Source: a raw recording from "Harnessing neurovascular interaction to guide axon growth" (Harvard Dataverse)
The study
The authors grow microvessels from human brain endothelial cells (hCMEC/D3, unlabelled) and GFP-labelled human brain pericytes in a collagen/hyaluronan gel inside a microfluidic device, and test their barrier function, among other things.

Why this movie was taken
It is one of several fields from device 5, inferred to be a May 2017 pilot of the barrier assay, in which 4-kDa FITC-dextran is perfused through the gel, outside the vessels. Cells and dye are inferred from the paper; no thrombin is stated for this recording. Age is about day 6; culture condition is unknown. Grey is 488 nm fluorescence, so GFP and dextran share one channel; places without either look dark. Live, single confocal plane, 1.24 µm/pixel (field about 635 µm), 203 frames over 132.8 min, 30 s apart, about 40 s from frame 128. Files are joined across pauses (after frames 12, 66, 127, 173, 179, 187, 195). Pump rate: unknown at first, 1 µL/min from frame 67, 3 µL/min from frame 128; perfusion onset unrecorded. Fixed contrast, gamma 0.7. Not registered: drift can move cells or take them out of plane. Abrupt view changes at frames 196, 197, 200, 201 and scattered seams are artefacts. A lumen need not be in view.

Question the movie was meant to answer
How does fluorescence change over time in the gel, and does dye enter or stay out of cells or any vessel lumens in the plane?

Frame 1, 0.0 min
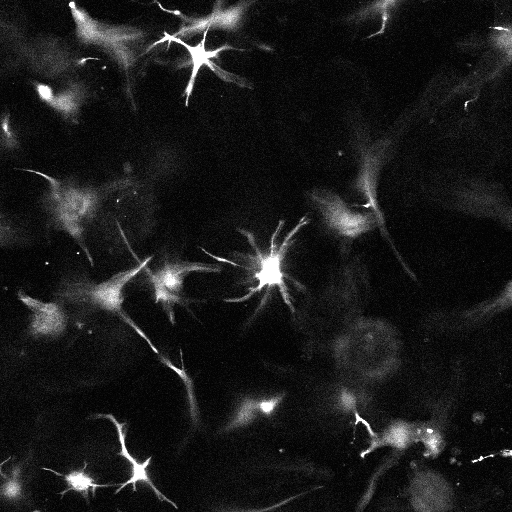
Human brain pericytes, which carry GFP, are spread through a soft collagen/hyaluronan gel beside brain endothelial cells that carry no label and so cannot be seen yet. In the brain, pericytes wrap capillaries and help endothelial cells maintain tight junctions and low transcytosis, which keep solutes from crossing the vessel wall. The experiment approaches that barrier from outside: 4-kDa FITC-dextran, small enough to pass through the gel's pores, is perfused around the cells. Intact membranes should exclude it, and a sealed lumen should stay darker than the gel, whereas a leaky one should fill.

At this moment the gel between cells is nearly black, so little or no dextran has reached this plane and nearly all the signal is probably pericyte GFP. Many pericytes look well spread and anchored in three dimensions: star-shaped bodies send out several tapering processes, and one cell extends a long, branched arm. Hazier cells and the faint disc about 80 µm wide probably lie above or below the plane; the disc is not evidence of a lumen. A cluster of rounded bodies with bright granules may be a stressed or fragmenting cell. No vessel can be identified until dye outlines whatever excludes it.

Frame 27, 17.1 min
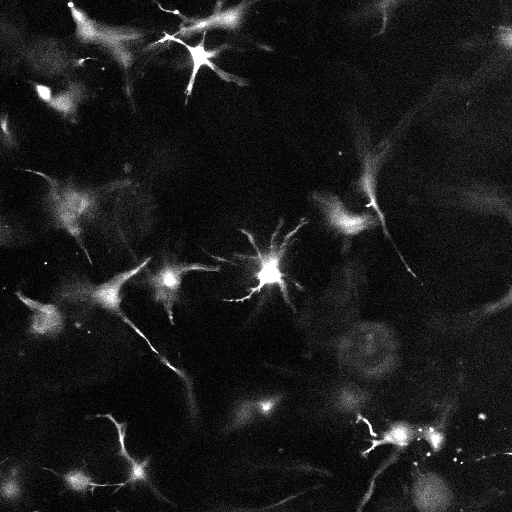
The first dextran is probably now reaching this plane. After about 10 min the gel on the side of the faint, elongated cells begins a slow, steady rise that has roughly doubled or more its signal there, while the gel around most other cells stays nearly black. Out-of-focus GFP from cells that hold still should not lift such a broad stretch of cell-free gel, so dye entering from one side fits better. It is still too faint to show what, if anything, excludes it, so the barrier has not been tested.

The pericyte bodies and main arms stay in place, as expected for cells anchored in matrix, where pericytes usually remodel over hours. Fine processes fade on several cells while other structures sharpen, including the granules beside the rounded cluster. These changes build up gradually across the interval, with no dominant step at the recording pause, so slow focus drift explains them better than coordinated retraction or new fragmentation. One arm of the central star-shaped pericyte now looks beaded and wavy, which could be local retraction or stress, or simply a different slice through it.

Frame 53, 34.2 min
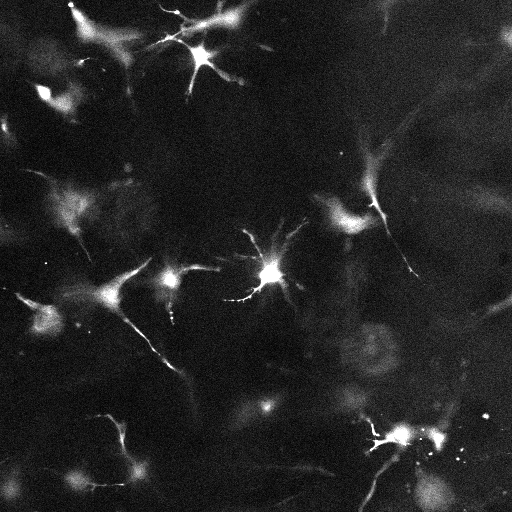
Dextran is spreading across this plane from the side where the faint, elongated cells lie. The gel there has risen steadily since the first trace about a quarter of an hour ago, without a sudden step, and the gel among the far pericytes follows roughly 12 min behind and remains much darker. This strengthens the earlier reading of dye: out-of-focus GFP should not fill the gel between cells so evenly, one side after the other, while the bright cell bodies stay about the same. A shallow gradient over hundreds of micrometres fits a small solute spreading through gel pores from a distant source, probably by diffusion with some flow.

The faint disc stands out less as the gel around it brightens, and no lumen is outlined. A small dark spot within the haze at that edge could be an unlabelled cell excluding dye, but the contrast is too low to be sure.

The pericytes keep their positions. The central cell's beaded arm holds its length, which argues against active retraction; its neighbour's short process now also looks beaded, through thinning or a focus shift.

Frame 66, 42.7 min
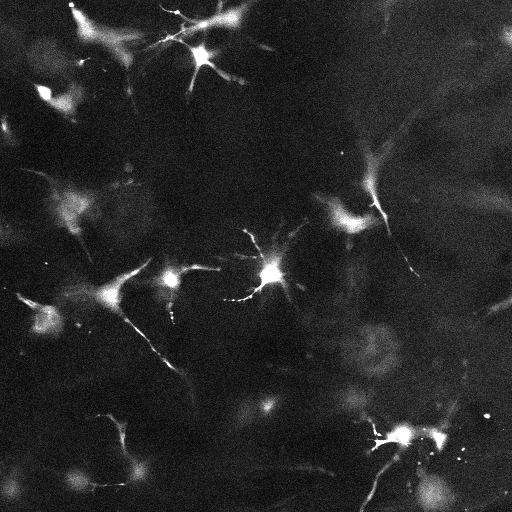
Dextran probably keeps seeping into this plane from the same side. The haze around the faint, elongated pericytes rises slightly and still grades into nearly black gel on the far side. There is no sharp front, which fits slow diffusion, perhaps with weak flow, through a hydrated matrix whose pores readily pass a 4-kDa solute. Intensity alone cannot separate these two modes of transport.

The large disc stays mottled and a little brighter than the gel around it. A sealed lumen should look darker as dye gathers outside, so out-of-focus pericyte GFP remains the better explanation. The dark spot at the edge persists, so an unlabelled cell excluding dye remains possible, but no vessel wall is outlined.

Pericyte bodies hold their places to within about 1 µm, and the beaded arms persist. Several thin branches fade, including some on the central cell, without their cell bodies pulling in, so a focus shift is likelier than coordinated retraction.

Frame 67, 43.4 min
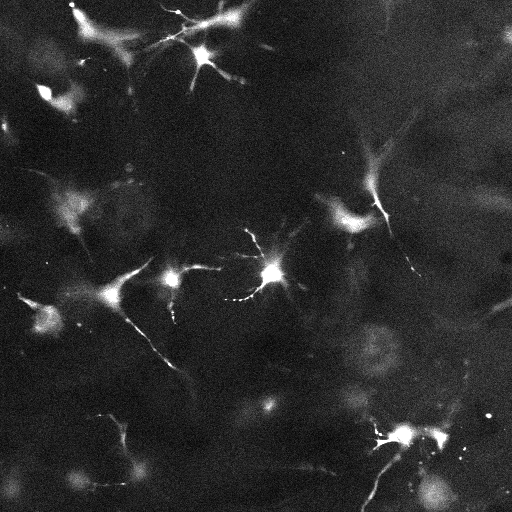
Dextran rises a small step across the whole plane. The gel around the faint, elongated pericytes and the large disc is brighter by nearly a fifth, and the much dimmer gel between the far pericytes gains by a similar fraction. The interval spans a recording pause of about 5 min before the 1 µL/min segment, and a rise continuing at roughly the earlier pace would produce most of this step. It therefore needs no sudden entry, and it is too early to credit the new flow.

The dark spot at the hazy edge now stands out more clearly. That fits an unlabelled cell, perhaps endothelial, excluding dye as the gel brightens around it, though its identity is still a guess. The disc looks more ring-like but stays brighter than the gel, so it still does not behave like a sealed lumen.

All the pericytes shift together by about 1 µm. The elongated cell's long process fades mid-length while its tip stays put, so a slight tilt or focus change explains this better than retraction.

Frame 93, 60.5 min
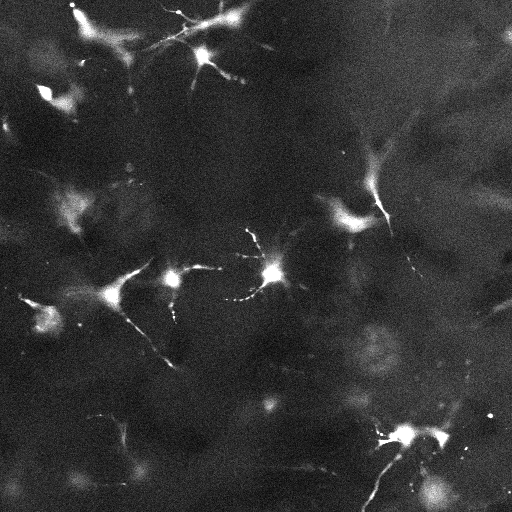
Dextran continues to build up in the gel, gradually and without a sharp front, during this first stretch at 1 µL/min. The haze is strongest around the faint, elongated pericytes and now reaches weakly between cells farther away, so the small solute is probably still spreading through the matrix pores. The steady rise does not show how much the flow adds to diffusion.

As the gel brightens, soft-edged dark patches emerge beside the elongated pericyte's thin process, between it and the large disc, and as streaks in the hazier gel. Unlabelled cells, perhaps endothelial, may be excluding dye there, but uneven gel or slow local filling could look similar. None forms a continuous tube, so no lumen or barrier can be identified. The disc loses contrast yet stays slightly brighter than the gel, still unlike a sealed lumen.

Pericyte bodies stay anchored. The elongated cell's process fades mid-length while its beaded tip stays in place, again favouring a focus change over retraction.

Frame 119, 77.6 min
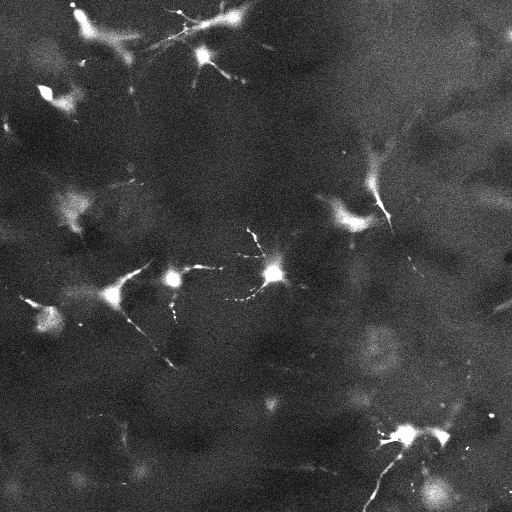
Dextran keeps accumulating in the gel, gradually and with no jump, as expected if the small solute is still permeating the matrix at 1 µL/min. Gel around the elongated pericyte brightens most, and the gel among the far pericytes rises more weakly. The broad margin between the two stays roughly in place instead of sweeping across, so local differences in gel structure or dye access may shape the gradient as well as distance from the source.

The dark patches beside the elongated pericyte and the curved band near its forked processes persist and sharpen as their surroundings brighten, as does the dark spot at the hazy edge. Their persistence favours stable dye-poor regions, possibly unlabelled cells, over brief lags in filling. None forms a closed vessel outline, so exclusion by endothelium remains unproven.

The pericytes stay anchored. The elongated cell's forked processes fade partly because the gel behind them brightens, so retraction need not be involved. GFP hides any dye inside these cells.

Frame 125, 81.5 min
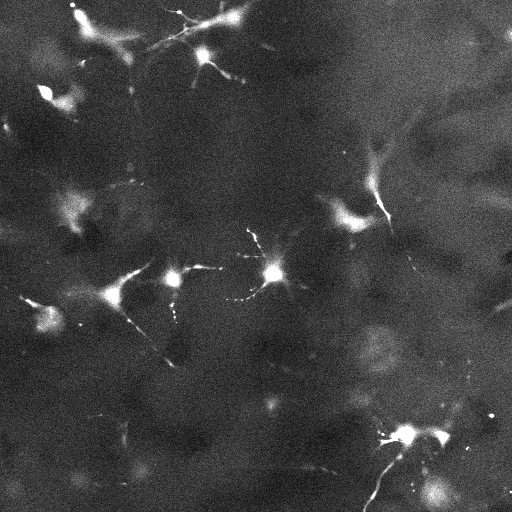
Dextran accumulates a little more in these three minutes, still at 1 µL/min. The gel around the elongated pericyte and the dimmer gel among the far pericytes brighten by similar small fractions, somewhat under a tenth, so dye is still arriving everywhere rather than only on the near side. The margin between them stays put, consistent with slow permeation through gel whose local properties set how much signal each region shows.

The dark patches and curved band near the elongated pericyte keep their shape and place. Smaller dark pockets also stand out near far pericytes, including one by the tip of a long process and another below a hazy cell body. Unlabelled cells excluding dye could explain them, but so could dense or slowly filling gel. None joins into a tube, so the endothelial barrier remains untested here.

The pericytes stay anchored. The elongated cell's faint fork can still be followed toward the dark band, which supports the earlier view that its fading was lost contrast or focus rather than retraction.

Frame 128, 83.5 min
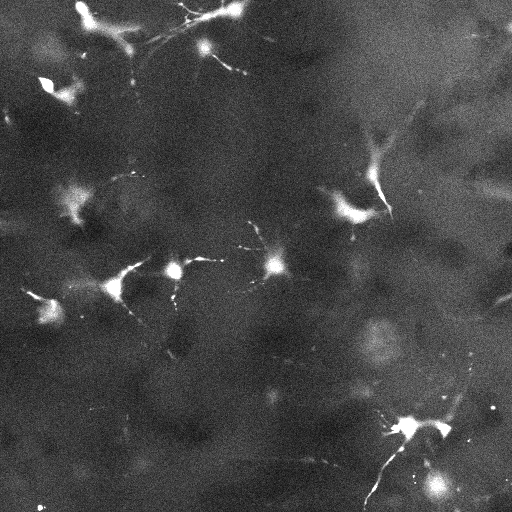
The gel and all its pericytes shift together by about 10 µm, most of it in the first step, before the recording pause and the probable switch to 3 µL/min in the latest frame. Shared displacement points to device drift or bulk gel movement rather than migration. The plane changes too: the central pericyte's lower beaded arm and the long process beside it fade, while the elongated cell's fork sharpens out to its tip. That reappearance supports the earlier reading that the fork had only lost contrast or focus, not retracted.

Dextran is level until the pause and roughly 10-20% higher after it. The pause lasted nearly 9 min, so this is what the earlier slow entry would deliver, and it shows no effect of faster flow yet. The oval dark pocket near the long process tip moves with the cells and stands out clearly. It is therefore a real dye-poor structure in the gel, possibly an unlabelled cell, rather than uneven illumination. It does not join into a tube, so no lumen can be identified.

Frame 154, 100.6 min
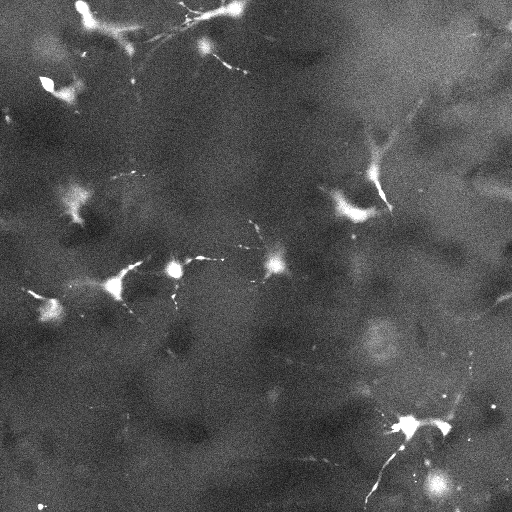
Dextran keeps permeating the gel at 3 µL/min, still as a slow, smooth rise with no front or jump. The gel among the far pericytes is now visibly hazier, while the gel beyond the elongated pericyte stays brightest. The margin between them softens but does not sweep across, so faster pumping has not produced an obvious convective wave here, and gel structure probably still shapes local access.

The filling gel throws dye-poor pockets into relief: the oval one, those under the hazy cell body and beside the triangular pericyte, and narrow slits near the large disc. They have persisted as the surrounding gel brightened, which favours unlabelled cells or dense matrix over brief filling lags. None joins into a walled tube, so the endothelial barrier remains untested. The disc, mottled and faintly ring-like, is still not darker than the gel.

The pericytes stay anchored. The triangular cell's long lower process and the central cell's lower arm fade, probably through slight defocus and lost contrast, though thinning is possible.

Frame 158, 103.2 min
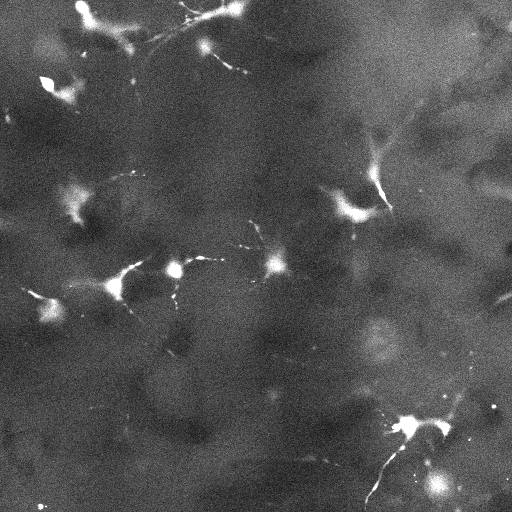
The dextran distribution barely changes over these few minutes at 3 µL/min: the gel beyond the elongated pericyte stays brightest, the far gel stays dimmer, and any further rise is too small to separate from frame-to-frame variation.

The dye-poor pockets also persist, including the oval one and the darker gel cupped between the crescent-shaped and elongated pericytes. In open, watery gel, a 4-kDa dextran would typically diffuse across a few tens of micrometres in seconds to tens of seconds, so a simple filling lag is now unlikely. Unlabelled cell bodies or matrix that admits less dye are better explanations. The cupped pocket could be a cell lying against a pericyte, but it has no closed wall, so it cannot be called a lumen.

The pericytes hold their positions. The elongated cell's fork dims, reappears and dims again within about two minutes, which supports focus variation rather than retraction and regrowth.

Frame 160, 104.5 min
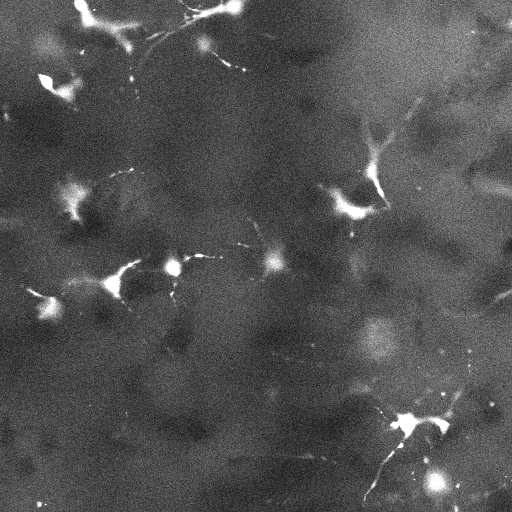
The dextran distribution holds steady over this short stretch at 3 µL/min. The gel beyond the elongated pericyte remains brightest, with no front or jump, so this interval says little about transport.

The pericytes move together by about 3-4 µm while keeping their spacing, which fits gel or device drift rather than migration. For one frame between, part of the field visits another depth: the upper pericytes give way to rounded cells, while the cells below stay, and all the familiar cells then return. This shows intact cells stacked in depth, and it makes focus the better reason why the elongated cell's fork sharpens while the central cell's arms and the triangular cell's lower process fade. At the other depth an elongated dark band lies beside a GFP pericyte; it could be an unlabelled cell or cord, but it has no visible wall.

The usual plane shows two dye-poor pockets more clearly: one between the triangular pericyte and its rounded neighbour, and one cupped by the crescent-shaped pericyte, whose thin arm now appears to meet the elongated cell's tip. Pericytes may be embracing unlabelled cells there, perhaps endothelial, but gel that admits less dye remains possible. Pericyte processes bordering a dark space are not an endothelial wall, so neither pocket can be called a lumen.

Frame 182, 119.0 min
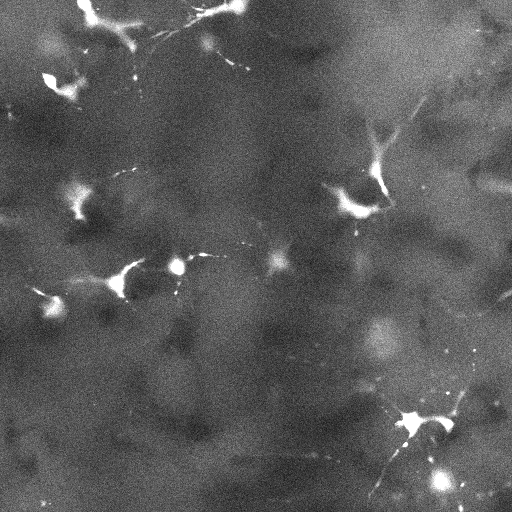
Dextran keeps permeating the matrix at 3 µL/min, slowly. Over about 17 min, recording pauses included, the gel beyond the elongated pericyte gains about 14% and stays brightest, while some of the dimmer gel among the far pericytes gains about a quarter. No front crosses the gel in this stretch.

The dye-poor pockets beneath the hazy pericyte, between the triangular and rounded pericytes, and cupped by the crescent-shaped pericyte keep their outlines. The last two also brighten, in step with the gel, and remain at about two-thirds of its signal. A slowly filling space should catch up with its surroundings, and these do not. That favours unlabelled cells excluding dye, with some blur from gel above and below, or dense matrix that holds less of it. None has a closed wall or a tubular course, so endothelial barrier function cannot be judged.

The pericytes drift together by about 5 µm while keeping their spacing, which fits gel or device movement rather than migration. The central pericyte's body blurs as its arms fade, and the elongated cell's fork dims and then sharpens again while its body stays intact, signs of a changing focal plane rather than remodelling.

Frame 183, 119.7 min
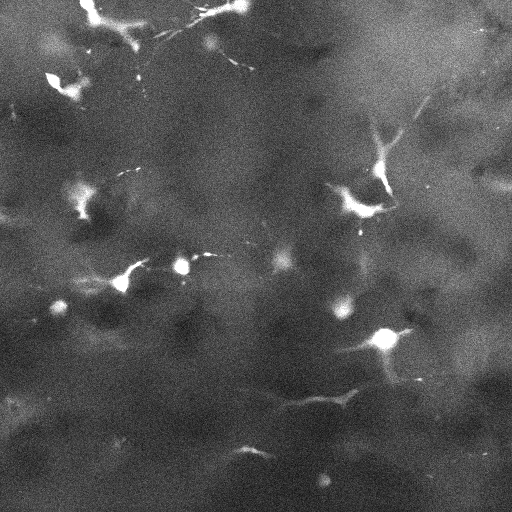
The pericytes have not rearranged. Within about 40 s, the large star-shaped pericyte with the beaded arm and its neighbours disappear while a round pericyte with three processes, a long branched process and a short curved one appear. That is far too fast for pericyte migration or death. The pericytes elsewhere keep their shapes and only move together by about 5 µm, so the focus probably jumped partway through this scan, leaving part of the field at another depth.

The new round body lies where a hazy patch stood before, once the shared drift is allowed for. That patch was therefore probably an out-of-focus GFP pericyte, not dye or a lumen, which shows that these cells occupy several depths.

Two dark pockets, under the triangular and rounded pericytes, seem to persist, perhaps because they extend in depth. Dextran looks unchanged around the elongated pericyte. Dimmer gel among the newly seen cells cannot be read as dye loss, and no lumen is outlined.

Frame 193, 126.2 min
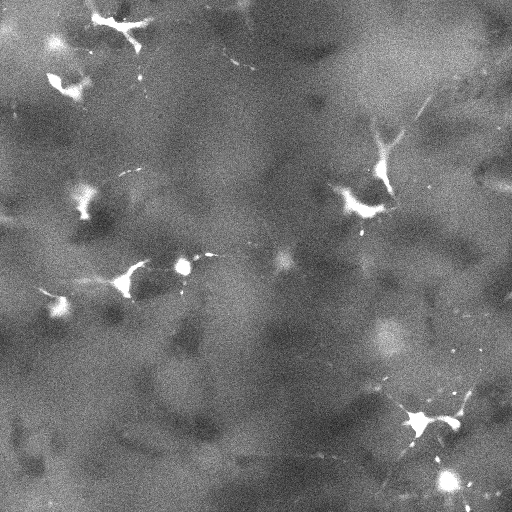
Dextran now surges through the gel, about ten times faster than before. From about 120-121 min the gel among the far pericytes brightens first, and the rise then spreads toward the elongated pericyte, the reverse of the dye's first arrival. By 126.2 min the far gel has gained roughly half again, the gel beyond the elongated pericyte only about a fifth. GFP structures that stay in focus do not brighten likewise, so this is dye, not stronger illumination. A broad wave crossing hundreds of micrometres within minutes suggests flow carrying dye through the matrix, but the pump was already at 3 µL/min, so the trigger is unknown.

The pockets between the triangular and rounded pericytes and in the crescent brighten in step with the gel and stay at about two-thirds of its signal. They neither lag nor catch up, so slow leakage into them is unlikely; unlabelled cells blurred by gel above and below, or dense matrix, remain possible. No closed wall marks a lumen.

The pericytes have not remodelled. By 121.0 min the star-shaped pericyte and its round neighbour are back, and the round cell with three processes has blurred into a hazy patch in the same place. At 126.2 min the long pericyte at the field's edge and part of its forked neighbour vanish while a nearby hazy body sharpens, probably another partial focus jump.

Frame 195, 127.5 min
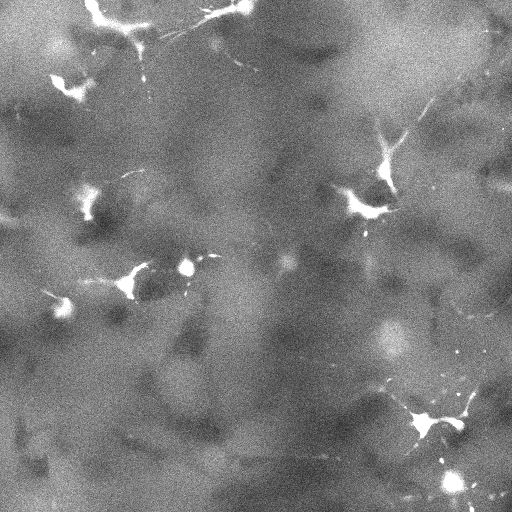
The dextran wave is still advancing. In little more than a minute the gel brightens by around 10-20% in much of the field, and the region beyond the elongated pericyte, which lagged earlier, now gains about a fifth as the wave reaches it. The rise is broad rather than sharp-edged, as expected if dye carried by flow also spreads by diffusion. The pockets between the triangular and rounded pericytes and inside the crescent-shaped cell brighten with it yet stay clearly darker than their surroundings. Fine GFP processes skirt the first, so a pericyte may be touching an unlabelled cell there. Dense matrix remains possible, and neither pocket has a demonstrable endothelial wall.

The pericytes are intact: the long cell at the field's edge and the missing part of its forked neighbour are back by 126.9 min with their earlier shapes, which supports a partial focus jump rather than loss or remodelling. In that same scan, the round pericyte below the star-shaped cell gives way to other processes, then returns at 127.5 min, another brief visit to a different depth. The cells then shift together by about 5 µm, as gel or device drift would produce. The star-shaped cell's lower arm fades toward its tip, but in this unsteady plane that is not good evidence of retraction.

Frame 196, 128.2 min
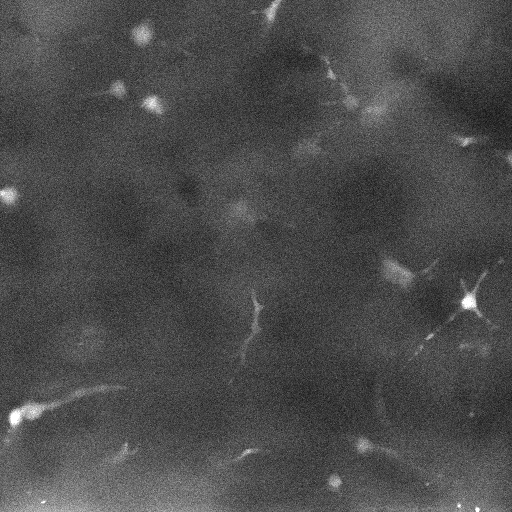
The pericytes have not rearranged. All the familiar cells, including the crescent-shaped, elongated and star-shaped ones, are replaced within about a minute by a different set. No migration or death could do that, and the change falls at a file join, so the recording has moved to another depth or another part of the gel.

The pericytes here also look varied. One with a compact body extends four or so thin arms, one of them beaded, another carries a long curved process, and several look rounded with few processes, perhaps less spread or simply cut through the body.

Dextran probably gives the background haze here, strongest along one edge of the field. The dimmer gel is not evidence of washout, since depth and local access both differ. A broad, soft-edged dark region about 90 µm across, roughly a third dimmer than the gel around it, and a smaller dark spot are dye-poor, but neither shows a wall, so no lumen can be identified. The earlier pockets are not in this view, so it says nothing about whether they admit dye.

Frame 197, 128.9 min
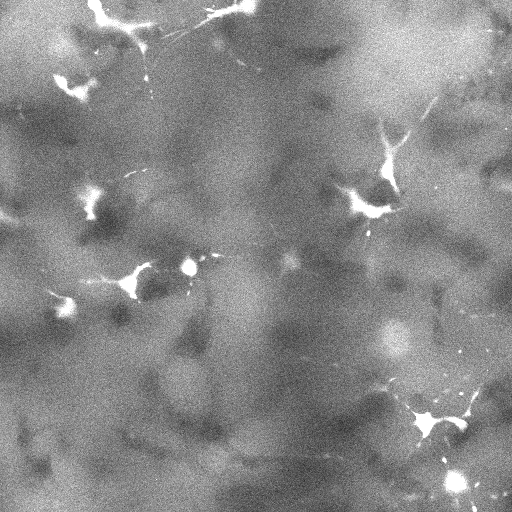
The familiar pericytes are back with their earlier shapes: the crescent-shaped cell and the forked, elongated one above it, the triangular cell with its rounded neighbour, and the star-shaped cell with beaded arms. Their return within 40 s shows that the other set of cells was a brief visit to another depth or place.

Dextran has kept rising. The jump in brightness from the last view comes from the change of depth, but set against this same plane at 127.5 min, the gel beyond the elongated pericyte's fork has gained about a fifth and the far gel only some 5-14%. The wave is therefore fading on the side it reached first and still filling the side it reached last.

The pockets under the hazy pericyte, beside the triangular cell and between the crescent and elongated cells remain darker than the gel, although the last two brighten in proportion to it. Those two, roughly 30-45 µm across and partly embraced by GFP-positive arms, could hold unlabelled cells, perhaps endothelial, that pericytes have contacted. Dense matrix remains possible. Their pericyte borders are incomplete and show no endothelial wall, so no lumen or barrier is established.

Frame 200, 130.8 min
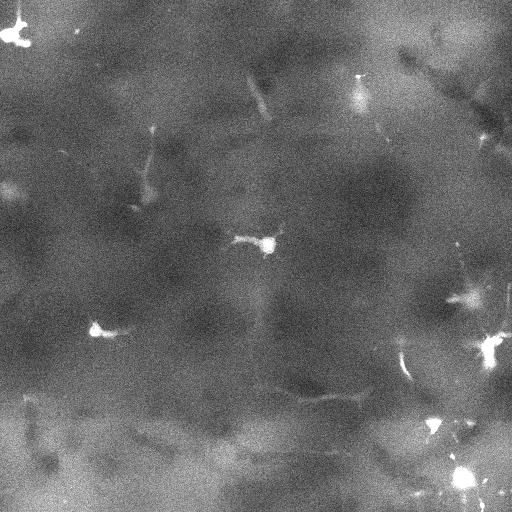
The pericytes have not remodelled; the plane has visited other depths of the same gel. At 129.5 min the star-shaped cell vanished, and the hazy patch above it resolved into a bright round body beside a long branched process, much as at 119.7 min. This strengthens the reading that the patch is an out-of-focus GFP pericyte. The star-shaped cell returned intact at 130.2 min. Now different pericytes fill most of the field, several with compact bodies and one or two short arms, while the star-shaped cell's lower body and its round neighbour remain, displaced about 10 µm by shared drift.

Dextran's wave is nearly complete: at 130.2 min, in the usual plane, the far gel was levelling off and only the gel beyond the fork was still gaining. The dimmer gel in the new view reflects depth, not washout.

Two dye-poor structures here are not one-off features. The soft-edged dark region, about 90 µm across, lies where one was seen at 128.2 min. A narrow dark band, roughly 150 µm long, crosses the brighter gel in the same place as the band glimpsed at another depth about half an hour earlier. A stable, elongated structure beside GFP cells makes an unlabelled endothelial cord or vessel conceivable, but a dense matrix strand could look alike. Neither shows a wall, so no lumen or barrier is demonstrated.

